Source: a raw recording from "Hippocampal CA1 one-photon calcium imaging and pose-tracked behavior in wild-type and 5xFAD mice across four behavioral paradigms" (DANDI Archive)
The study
The authors image dorsal CA1 through a GRIN lens with a head-mounted miniscope in freely moving mice, in open fields and a contextual fear task, for asking how cells represent place, movement, objects and context across days, genotypes and treatments (saline or the NMDA-receptor blocker MK-801).

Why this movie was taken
One of 201 sessions, not chosen for its content. A wild-type female, 13 months old, is in a round 98 cm open field on day 2 of 3; the clip starts 133 s into the session, about 5 min after saline (control). Neurons express GCaMP6s, brighter when calcium rises. Left: fluorescence, fixed contrast. Right: local dF/F above each pixel's 30th percentile, diffuse background removed, black 0 to white +20.2%; field-wide changes show only on the left. Each frame averages 10 raw frames, about 0.34 s apart, for 59.43 s, so fast events are blurred. Pixels 2.45 µm. The authors corrected motion; bleaching is uncorrected; compression leaves blocky texture. Scored behaviour: by the wall throughout, 2 s mean speed 0-1 cm/s; motionless 30.5-31.8 and 32.9-34.1 s.

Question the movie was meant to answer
Which cells change in calcium, when and where, and does any change accompany the scored behaviour?

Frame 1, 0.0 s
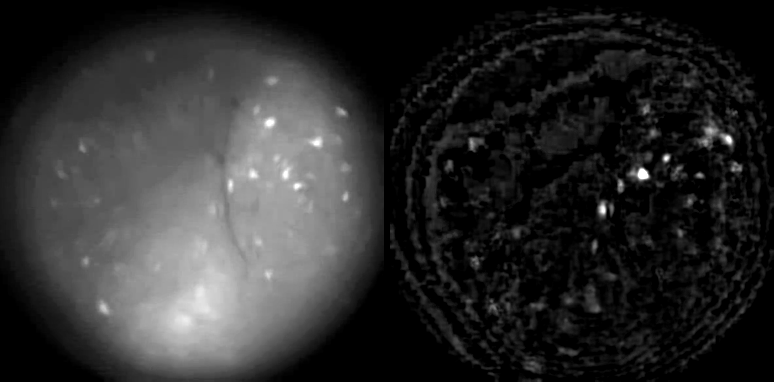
The neurons here are mostly CA1 pyramidal cells, seen through the GRIN lens as small bright somata above a diffuse glow from out-of-focus cells and neuropil. A blood vessel crosses the field as a dark curved line, because haemoglobin absorbs light. When a pyramidal cell fires, especially in bursts, voltage-gated channels and NMDA receptors admit calcium, which GCaMP6s reports with a decay lasting around a second or more. In other work, many CA1 cells fire at particular places, so only a sparse subset is active at once. This saline session tests which cells are active while a wild-type mouse barely moves beside the wall, and whether her brief pauses matter.

At the start, a minority of cells is raised, and unevenly. One soma just beyond the vessel, on its cell-rich side, is far above its own baseline, beyond what the dF/F display can show. A smaller focus nearby, a dim cell just across the vessel and a cluster near the lens edge are also raised. Raw brightness is a poor guide to this: the brightest soma on the cell-rich side shows almost no dF/F, so it is near its baseline, probably through strong expression or steadily high calcium, whereas the dim cell across the vessel is clearly elevated. One frame cannot tell rising from decaying transients.

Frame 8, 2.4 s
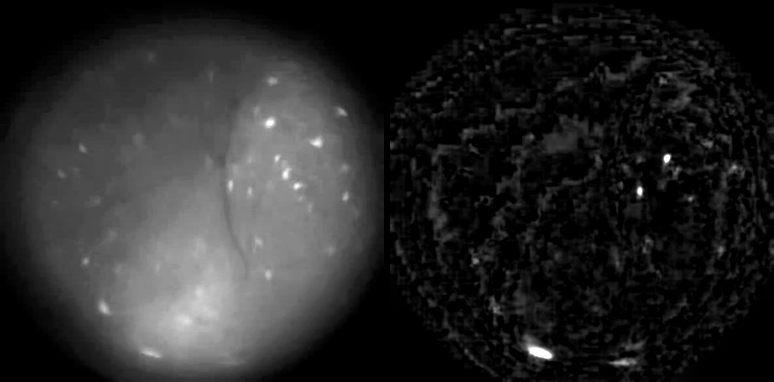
The active set of CA1 cells turns over within about two seconds. The strongest soma beyond the vessel was on its falling phase: its calcium signal roughly halves in the first 0.7–0.8 s and is near baseline by 2.0 s, as is the cell just across the vessel. This fits firing having stopped, with calcium then pumped out or buffered and GCaMP6s releasing it. The smaller nearby focus instead brightens, peaks around 1.3 s and stays up, and a neighbouring soma rises by 1.0 s and holds, so adjacent cells are probably driven by different inputs.

Between 0.7 and 1.3 s an elongated source at the lens edge brightens sharply, with a fainter one farther along the edge, and both persist. These are probably active cells stretched by the lens's edge aberrations; the rest of the image stays in register, so a tissue shift is unlikely to explain them.

The diffuse glow peaks around 0.7 s and then dims, so a broader episode of neuropil and deep-cell activity was ending as these cells took over. The mouse is not in a scored pause, so this turnover does not depend on one.

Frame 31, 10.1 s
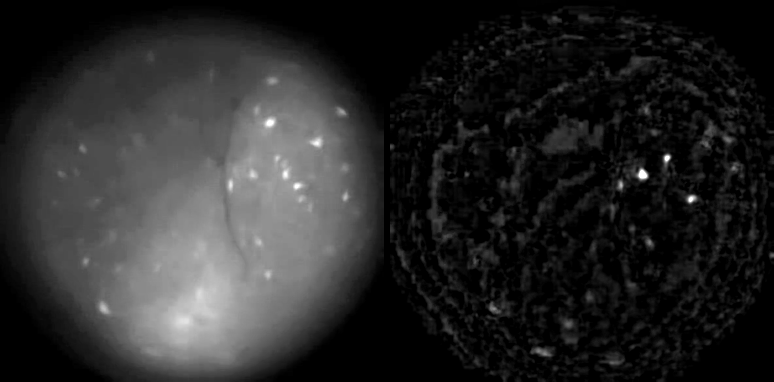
CA1 activity passes between small sets of cells, with a lull before a familiar set fires again. The two neighbouring somata that were up at 2.4 s decay by 5.0 s, as a soma nearer the far lens edge and a pair beyond it rise. The cell just across the vessel, active at the start, also fires again at 4.0–5.0 s with a modest rise in diffuse glow. The soma near the lens edge peaks around 5.4 s and is nearly at baseline by 7.4 s, while a different cell beside it is raised. At 8.7 s the field is close to quiet. From 9.4 s three cells light up together: the soma near the vessel that was strongest at the start, one of the 2.4 s pair and the 5.0 s soma. All three had fired before, so they are readily recruited.

The elongated lens-edge source peaks around 2.7 s and fades over some seven seconds, much slower than its neighbours, probably as firing tapers off. Its independent timing, in an image that stays in register, argues against a whole-field shift.

No scored pause falls here, so spontaneous or local-input-driven firing is likely.

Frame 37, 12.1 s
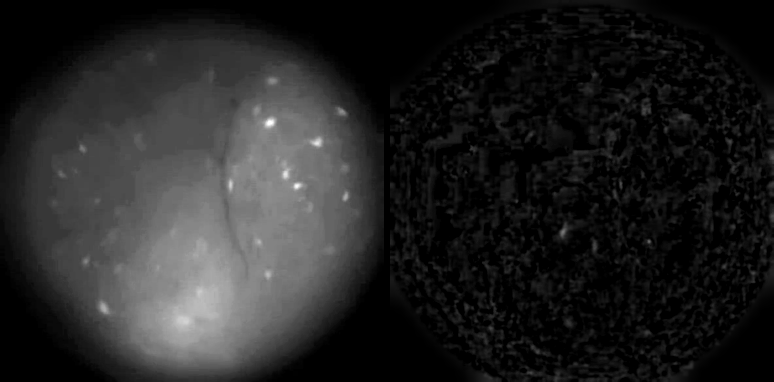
The CA1 cells that lit up at 10.1 s stop firing together, and the field returns to a lull. The strong soma near the vessel and the two reactivated cells are already declining at 10.4 s, roughly halve by 10.7 s and are almost at baseline by 11.4 s. A fall over about a second suits GCaMP6s releasing calcium as pumps and buffers clear it, with little further spiking. Since they also rose together, within about 0.7 s, the three were briefly co-active, perhaps through common input or a population burst, though similar indicator kinetics would also align decays that began together.

The diffuse glow dims over the same seconds, which fits neuropil and deeper cells quietening too. The vague patch across the vessel follows this field-wide glow, so it is probably background left by the processing and not a cell.

At 11.8 to 12.1 s a faint, blurred source shows on the hazier side of the vessel, probably a weakly active, deeper cell. No scored pause accompanies the lull.

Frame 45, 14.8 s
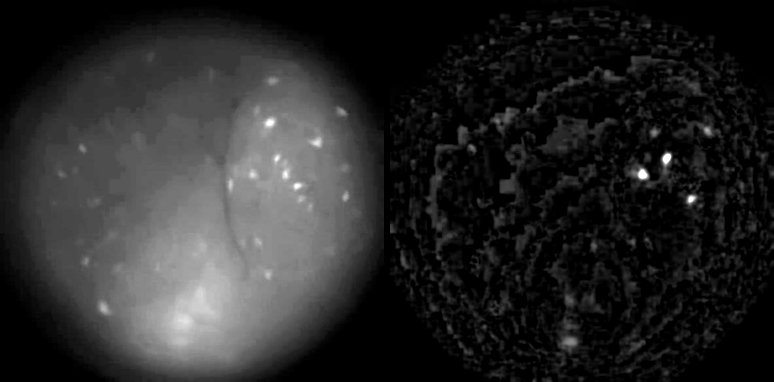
The lull ends as CA1 pyramidal cells beyond the vessel switch on one after another. One soma there is barely raised at 13.4 s, bright by 13.8 s and still very high at 14.8 s. A second, toward the lens edge, has joined by 14.4 s, and a third jumps up between 14.4 and 14.8 s. These are the same three somata that fired together at 10.1 s, so they probably share input, though each could simply be excitable. Onsets spread over about a second argue against a single sharp-wave ripple, which typically lasts around 100 ms; successive bursts under shared excitatory drive are more likely. The first cell probably fired repeatedly, since its signal climbs again at 14.4 s when a single brief burst would already be decaying.

Diffuse glow also brightens by about a tenth between 14.1 and 14.8 s, probably from neuropil and deeper cells becoming active together. The image stays in register, so movement does not readily explain the new cells. No scored pause accompanies this recruitment.

The faint, blurred source across the vessel is gone by 13.1 s, so it was brief.

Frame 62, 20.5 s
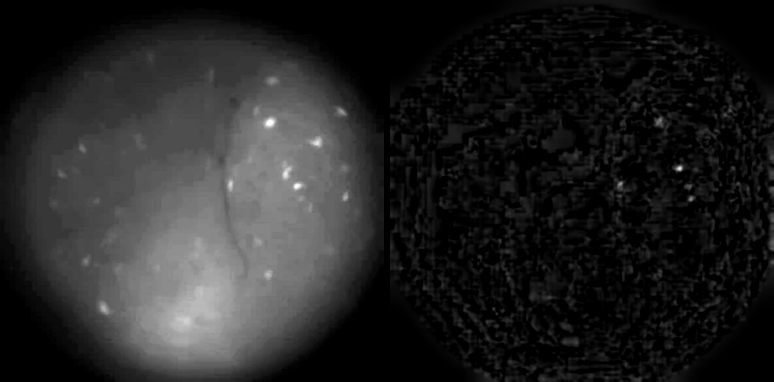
CA1 passes through a several-second period of heightened activity, then quietens. The four somata that dominate it beyond the vessel follow different time courses. The vessel-side member of the 14.8 s trio falls by more than half between 14.8 and 15.8 s, is close to baseline at 16.5–16.8 s and bright again at 17.5 s. The one nearest the lens edge also fades but returns at 18.1–18.5 s, brighter than before. Recovery from near baseline needs new calcium entry, so these two fired separate bouts. The third peaks around 15.3 s and declines gradually. A fourth cell switches on at 15.4 s, peaks around 16.5 s, rebounds near 19.8 s and is still clearly raised at 20.5 s, so renewed spiking is more likely than indicator decay alone.

Recruitment is broadest at 17.5–18.8 s, with sources also rising across the vessel and at the upper lens edge. The diffuse glow peaks then and has dimmed by 20.5 s, which fits wider neuropil and deep-cell activity subsiding. No scored pause falls here, so neither the active period nor its end depends on one.

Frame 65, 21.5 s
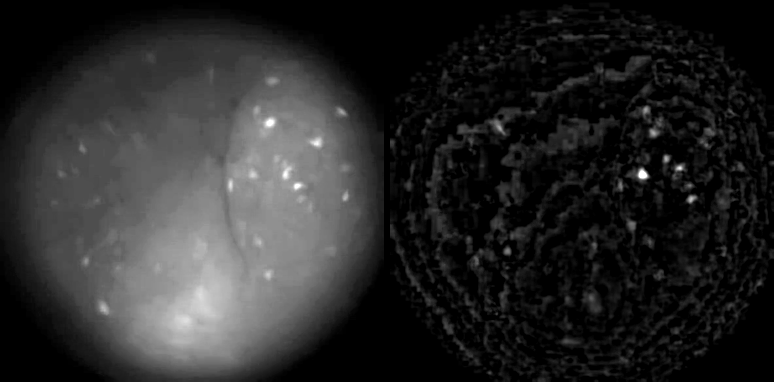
The quiet spell at 20.5 s is brief: within a second, a new wave of CA1 pyramidal firing begins. The soma between the vessel and the bright central group, the vessel-side member of the earlier trio, is barely raised at 20.8 s, beyond the top of the dF/F range by 21.2 s and still there at 21.5 s. It was almost invisible in raw fluorescence and is now a distinct cell, so a strong burst from low calcium is likely. Somata farther along the cell-rich side rise by 21.2 s, as does the trio's member toward the lens edge, and its third member joins by 21.5 s, so the trio is raised together again. The cell already active at 20.5 s peaks around 20.8 s, then fades, so it led this group.

Diffuse glow rises by about a tenth with them, suggesting shared excitation of neuropil and deeper cells. The brighter haze lowers the vessel's contrast without widening it, so a focal shift is not needed to explain the new cells. No scored pause accompanies this recruitment.

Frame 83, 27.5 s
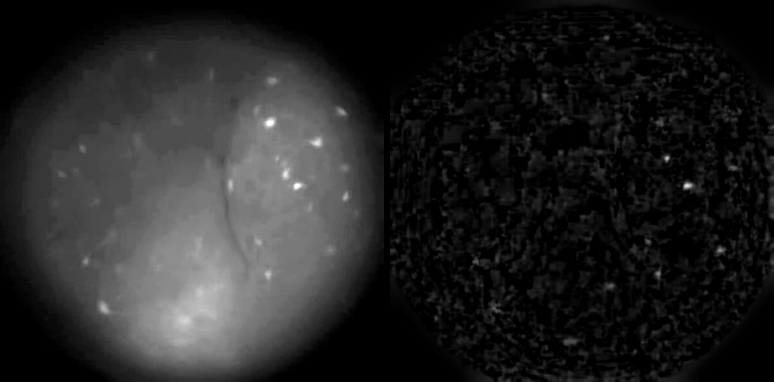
CA1 fires in one more broad wave, then quietens as different cells take turns. The soma between the vessel and the central group falls by about two-thirds by 22.5 s, brightens again to 23.5 s and is nearly silent by 24.8 s, so it probably fired two bouts. Meanwhile a cell near the vessel's lower end peaks around 22.5–22.8 s and declines. At 23.2–23.5 s, sources across the vessel also light up, one elongated and one blurred, so recruitment spans both sides, and the diffuse glow peaks around 23.8 s. By 24.5 s blurred patches rise within the brightest glow, probably deeper cells or neuropil; they last until about 26 s.

As the wave wanes, one small central soma switches on abruptly at 25.9 s, peaks at 26.2 s and is decaying at 27.5 s, while its bright neighbour stays modestly raised from 23 s onward.

The field-wide glow has dimmed by 27.5 s while bright somata stay distinct, fitting less background activity. The mouse's mean speed registers about 1 cm/s from 22 to 26 s, so slight stirring overlaps the glow peak, although firing began before. This lull precedes the first scored pause by three seconds.

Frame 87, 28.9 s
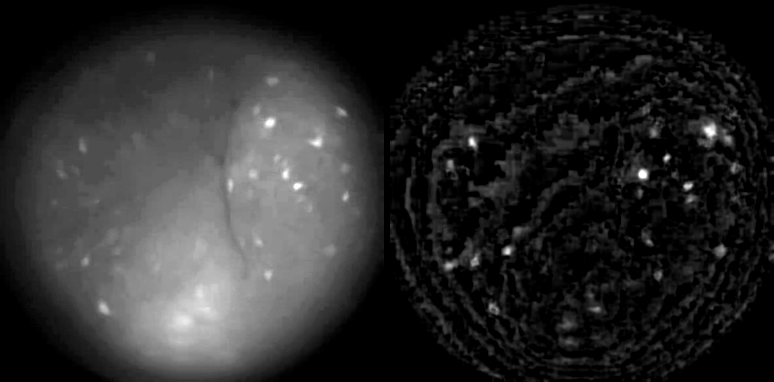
The lull ends after 27.9 s, as CA1 pyramidal cells are again recruited in steps. The soma between the vessel and the central group, the one that fired at 21.5 s, is faint at 28.2 s, strong by 28.5 s and brighter still at 28.9 s. A rise over several frames suggests continuing spikes adding calcium faster than it is cleared. The small central soma, which had been decaying, doubles in brightness by 28.5 s, so it fired a second bout, while its neighbour stays modestly and steadily raised.

By 28.9 s, recruitment has spread: a soma near the upper lens edge jumps from a weak haze, and several sources rise across the vessel. Diffuse glow grows by about a tenth, fitting shared excitation of neuropil and deeper cells. The vessel keeps its width under the brighter haze and the image stays in register, so firing explains the new sources better than a tissue or focal shift. The wave begins about two seconds before the scored pause, so the pause did not trigger it.

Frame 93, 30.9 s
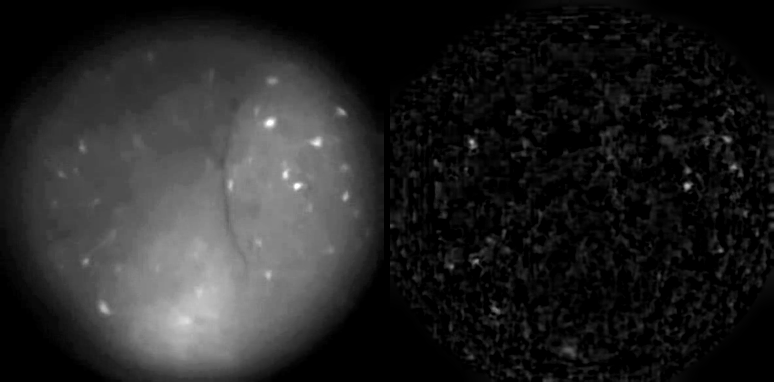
The wave that began near 28 s subsides unevenly as the mouse enters her first scored pause. The soma between the vessel and the central group fades from 28.9 s and is almost at baseline by 30.2 s, so its firing probably stopped or dropped sharply, leaving calcium clearance and GCaMP6s unbinding to set the decay. Other cells are still active meanwhile: a soma at the lens edge and one far across the vessel are high from 29.2 to 29.9 s. In the central group, a soma rises by 29.9 s, peaks around 30.2 s and declines, beside one that stays raised throughout, so firing passes on even as the wave wanes.

By 30.9 s only a few sources remain and the diffuse glow has dimmed, fitting less neuropil and deep-cell activity. Bleaching is an unlikely cause, because the glow settles to about the same floor as in earlier lulls. Most of the decline precedes the pause at 30.5 s, so the pause did not start it; mean speed was already registering zero while the wave rose. Similar lulls came without scored pauses.

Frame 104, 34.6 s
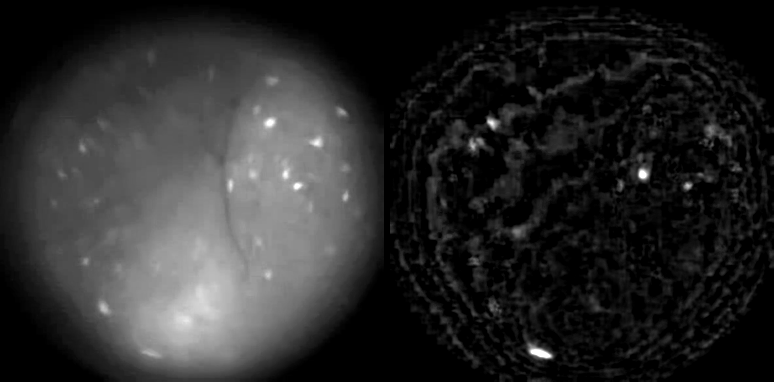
CA1 stays sparsely active through the two pauses, then broader recruitment returns just after the second. At 31.6 s, within the first pause, one central soma is almost alone. It stays raised, with little change, through both pauses, the gap between them and up to 34.6 s, so sustained or repeated firing is more likely than one decaying burst.

At 31.9 s, as the first pause ends, three sources across the vessel brighten together, then weaken by 32.9 s. Two are elongated, so they could be processes or cells blurred by the lens; the image stays in register and mean speed reads zero, so nothing recorded points to movement. Activity there strengthens again from 33.9 s.

Within the second pause, an elongated source beside the steady central soma rises by 33.2 s, and the elongated lens-edge source seen in the first seconds switches on by 33.9 s and grows. By 34.6 s the soma between the vessel and central group fires strongly again as diffuse glow starts to rise, at the start of a stretch when speed again registers about 1 cm/s. Activity starts both inside and outside pauses, so no consistent pause response emerges.

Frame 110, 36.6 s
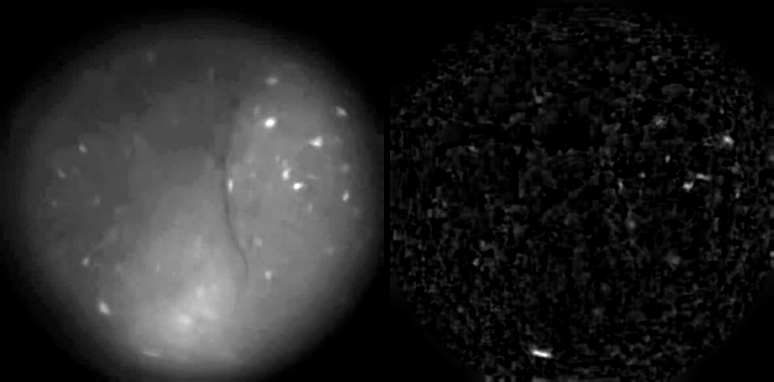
The recruitment after the second pause gathers a local group of CA1 cells, then collapses within about a second. The soma between the vessel and the central group is strongest at 34.9–35.3 s, has lost half its signal by 35.9 s and is almost at baseline by 36.6 s. A small source beside it joins at 34.9 s and a soma in the central group is strong by 35.3 s. Their overlapping activity suggests shared drive, while the later decay fits spiking stopping and calcium being cleared.

Firing meanwhile passes outward: a soma near the far lens edge and an elongated source beyond the central group brighten at 35.9–36.3 s as the first group fades. The lens-edge source by the brightest glow peaks around 34.6 s and declines slowly, still raised at 36.6 s, so tapering spikes are likely.

Across the vessel, sources fade and the diffuse glow, which peaked near 35 s, dims, fitting less neuropil and deep-cell activity. Mean speed registers about 1 cm/s here, so slight stirring accompanies the peak but does not sustain it. No scored pause accompanies this decline.

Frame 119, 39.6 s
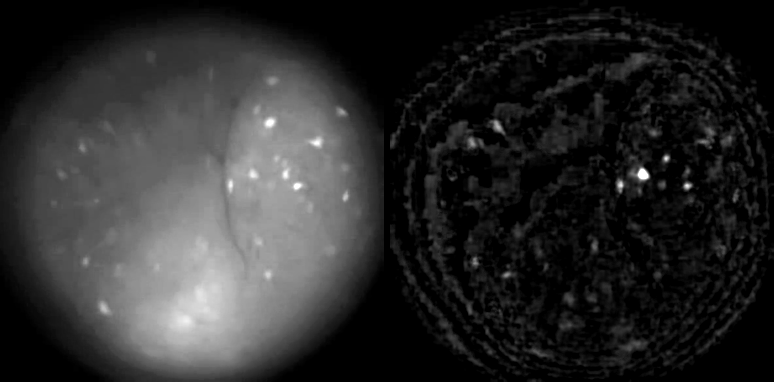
CA1 goes through a brief lull and then starts another broad recruitment, again involving the soma between the vessel and the central group. By 37.6 s the lens-edge source by the brightest glow has weakened and most earlier cells are near baseline, while an elongated source across the vessel rises alone, peaks around 37.9 s and wanes by 38.6 s. A small soma in the central group fires by 37.9 s, stays high to 38.9 s and has dropped by 39.6 s.

The recurring soma reappears at 38.9 s and is beyond the top of the dF/F range by 39.6 s, consistent with an accumulating burst of spikes. The cell by the vessel, another central cell and several sources across the vessel are raised with it. This soma also joined activity at 10, 14, 17.5, 21, 23.5, 28 and 34 s, so it probably receives the shared drive strongly, though firing tied to her nearly unchanged location is possible. The diffuse glow brightens by about a fifth from its floor, as neuropil and deeper cells presumably join. No scored pause accompanies this onset.

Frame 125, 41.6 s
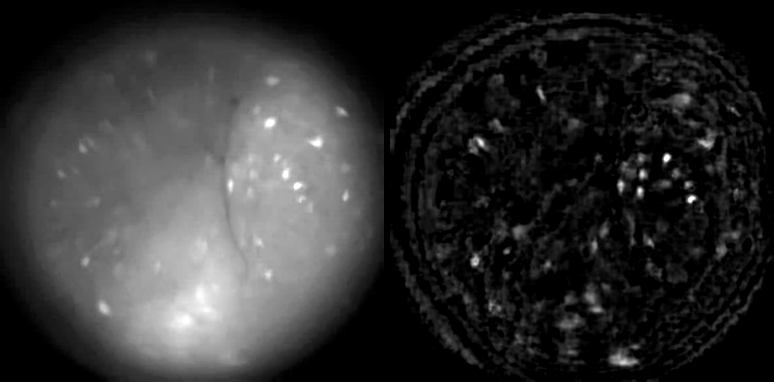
The recruitment widens from a local cluster of CA1 cells to much of the field as its leader winds down. The soma between the vessel and the central group is at its strongest until 40.0 s, then declines gradually over the next 1.6 s, probably because spiking tapers while calcium is cleared. A soma just beyond the central group jumps from near baseline to very bright between 40.0 and 40.3 s and stays raised, so it probably keeps firing. A smaller cell beside the leader also rises by 40.3 s and persists. Faint sources around them strengthen as the leader fades, so they are not just its scattered light.

One central soma weakens around 40.3 s, then brightens again by 41.0 s, suggesting renewed spiking. At the lens edge, the fainter of the two sources seen near 1 s switches on by 40.3 s, while the elongated one that fired near 34 s stays quiet, so the two are not driven identically.

By 41.6 s roughly twice as many sources are raised as at 40 s and the diffuse glow is at its brightest so far, so shared excitation is still growing. Mean speed registers about 1 cm/s from 40 s; no scored pause accompanies this spread.

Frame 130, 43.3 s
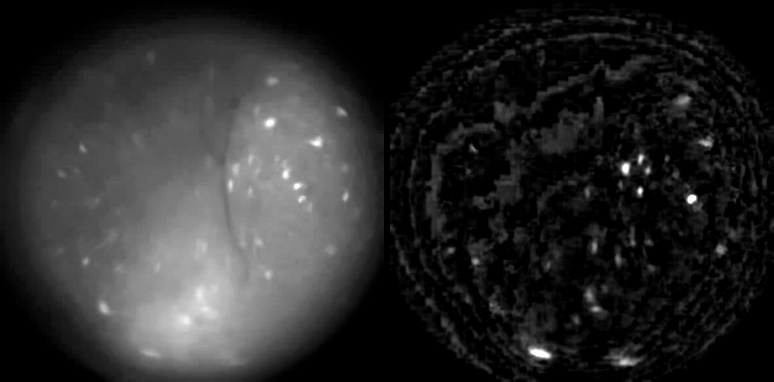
CA1 recruitment reaches its broadest point of the clip around 42 s, then narrows while the local cluster swaps members. At 42.0 s over twice as many sources are raised as in earlier waves since the opening and the diffuse glow is at its maximum; by 43.3 s both have fallen clearly, so the shared excitation is brief.

Between the vessel and the central group, one soma brightens sharply by 42.0 s, holds to 42.3 s and then declines. Its vessel-side neighbour rises at 42.6 s and dominates by 43.0–43.3 s. A soma just below them strengthens to 42.6–43.0 s, then eases. Staggered peaks among such close cells point to separate bursts within a shared active period. In the central group, the soma on the lower lens-edge side dips around 42.0–42.3 s, then more than triples by 43.0 s, probably through renewed spiking, while one nearer the top fades. Compact sources beside the lower vessel also peak around 42.3–42.6 s.

At the lens edge, the elongated source active near 1 s and 34 s is faint at 43.0 s and intense at 43.3 s, so it bursts again; the other edge source stays raised. Mean speed registers about 1 cm/s; no scored pause accompanies this turnover.

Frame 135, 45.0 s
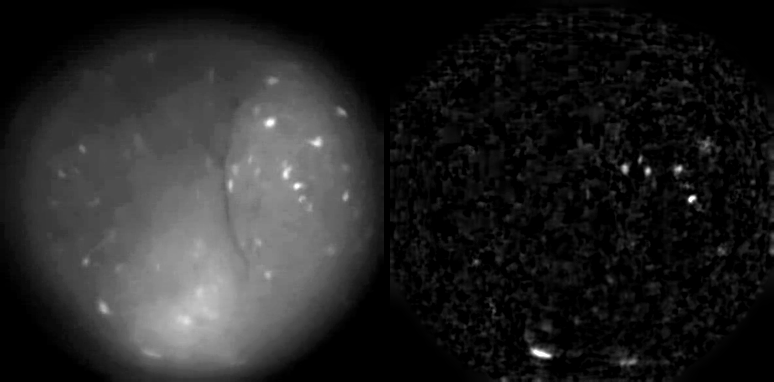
The CA1 cluster winds down, but a few cells keep firing and two more take over. Between the vessel and the central group, the vessel-side soma that dominated at 43.3 s declines gradually and is still raised at 45.0 s, probably through tapering spikes. The soma below it fades by about 44.3 s. Meanwhile their neighbour on the central-group side, weak at 43.6–44.0 s, brightens by 44.3 s and holds, and a central soma switches on by 44.7 s. These staggered rises during a general decline need new calcium entry, so the local active period continues with fewer cells.

The central soma on the lower lens-edge side loses about half its signal by 44.3 s, then picks up slightly at 44.7 s, so some spiking probably continues. The lens-edge source that burst at 43.3 s peaks near 43.7 s and declines slowly, whereas the other lens-edge source dims almost to baseline by 44.7 s, so that pair is not driven identically. Blurred sources near the lower vessel fade by 44.0 s and the diffuse glow falls back to its resting level, fitting less deep-cell and neuropil activity. Mean speed drops to zero from 44 s; no scored pause accompanies this.

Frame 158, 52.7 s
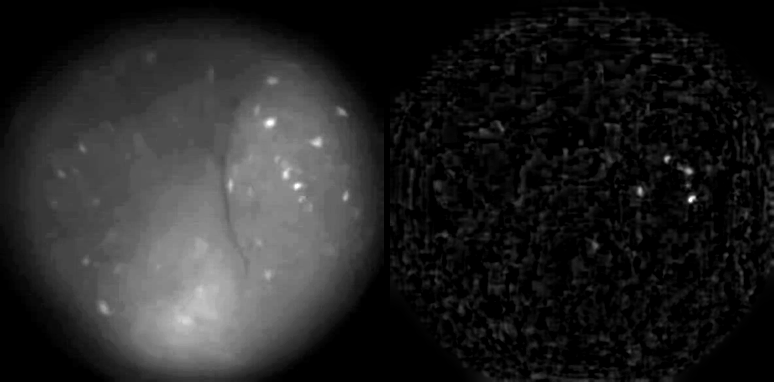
CA1 activity narrows to a few pyramidal cells, then passes between members of the central group. The central soma that switched on at 44.7 s is strongest at 45.3–45.7 s, falls by about two-thirds to 48.0 s, then climbs again to nearly its first peak at 49.7 s. That recovery needs new calcium entry, so it fired at least two bouts. It weakens by 51.4 s and is nearly at baseline by 52.7 s. Its lower neighbour does the reverse: silent by 47.7 s, it is bright again at 51.4 s and stays raised. Another central soma switches on at 50.7 s, peaks at 51.0 s and is fading at 52.7 s, when a soma nearer the vessel has risen. A small soma between the first two fires briefly at 47.3–48.0 s and again from 52.4 s.

Nearer the vessel, the vessel-side soma fades by 47.7 s, while its neighbour dips and recovers at 49.0 s. The lens-edge source declines gradually to baseline by 50.0 s, as firing tapers. The diffuse glow stays near its floor, so this is cell-specific firing without a broad wave. No scored pause occurs here, and mean speed reads zero.

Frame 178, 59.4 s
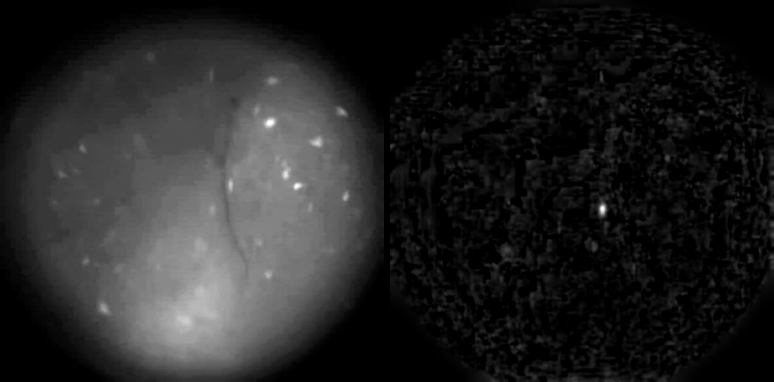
CA1 falls into its longest lull of the clip, ended by one pyramidal cell firing almost alone. By 53.7 s the soma nearer the vessel is close to baseline and two central cells have weakened. The small soma between those two peaks last, at about 53.4 s, then drops within a second. By 55.1 s nearly all are at or close to baseline, which fits spiking stopping and calcium being cleared. Only weak activity follows: the recurring soma between vessel and central group is faintly raised from 55.4 to 56.8 s, and a blurred patch far across the vessel, probably a deeper cell or neuropil, glows weakly from about 56 s.

At 58.8 s a compact soma just across the vessel switches on, and by 59.4 s it is strongly raised and distinct in raw fluorescence. It is the cell that was active in the first seconds, so a fresh burst is likely.

No scored pause falls here. Across the clip, lulls and waves occur with and without pauses. More cells are raised, however, when mean speed registers about 1 cm/s than when it reads zero, as throughout these last fifteen seconds, so slight movement or the arousal behind it probably favours recruitment.

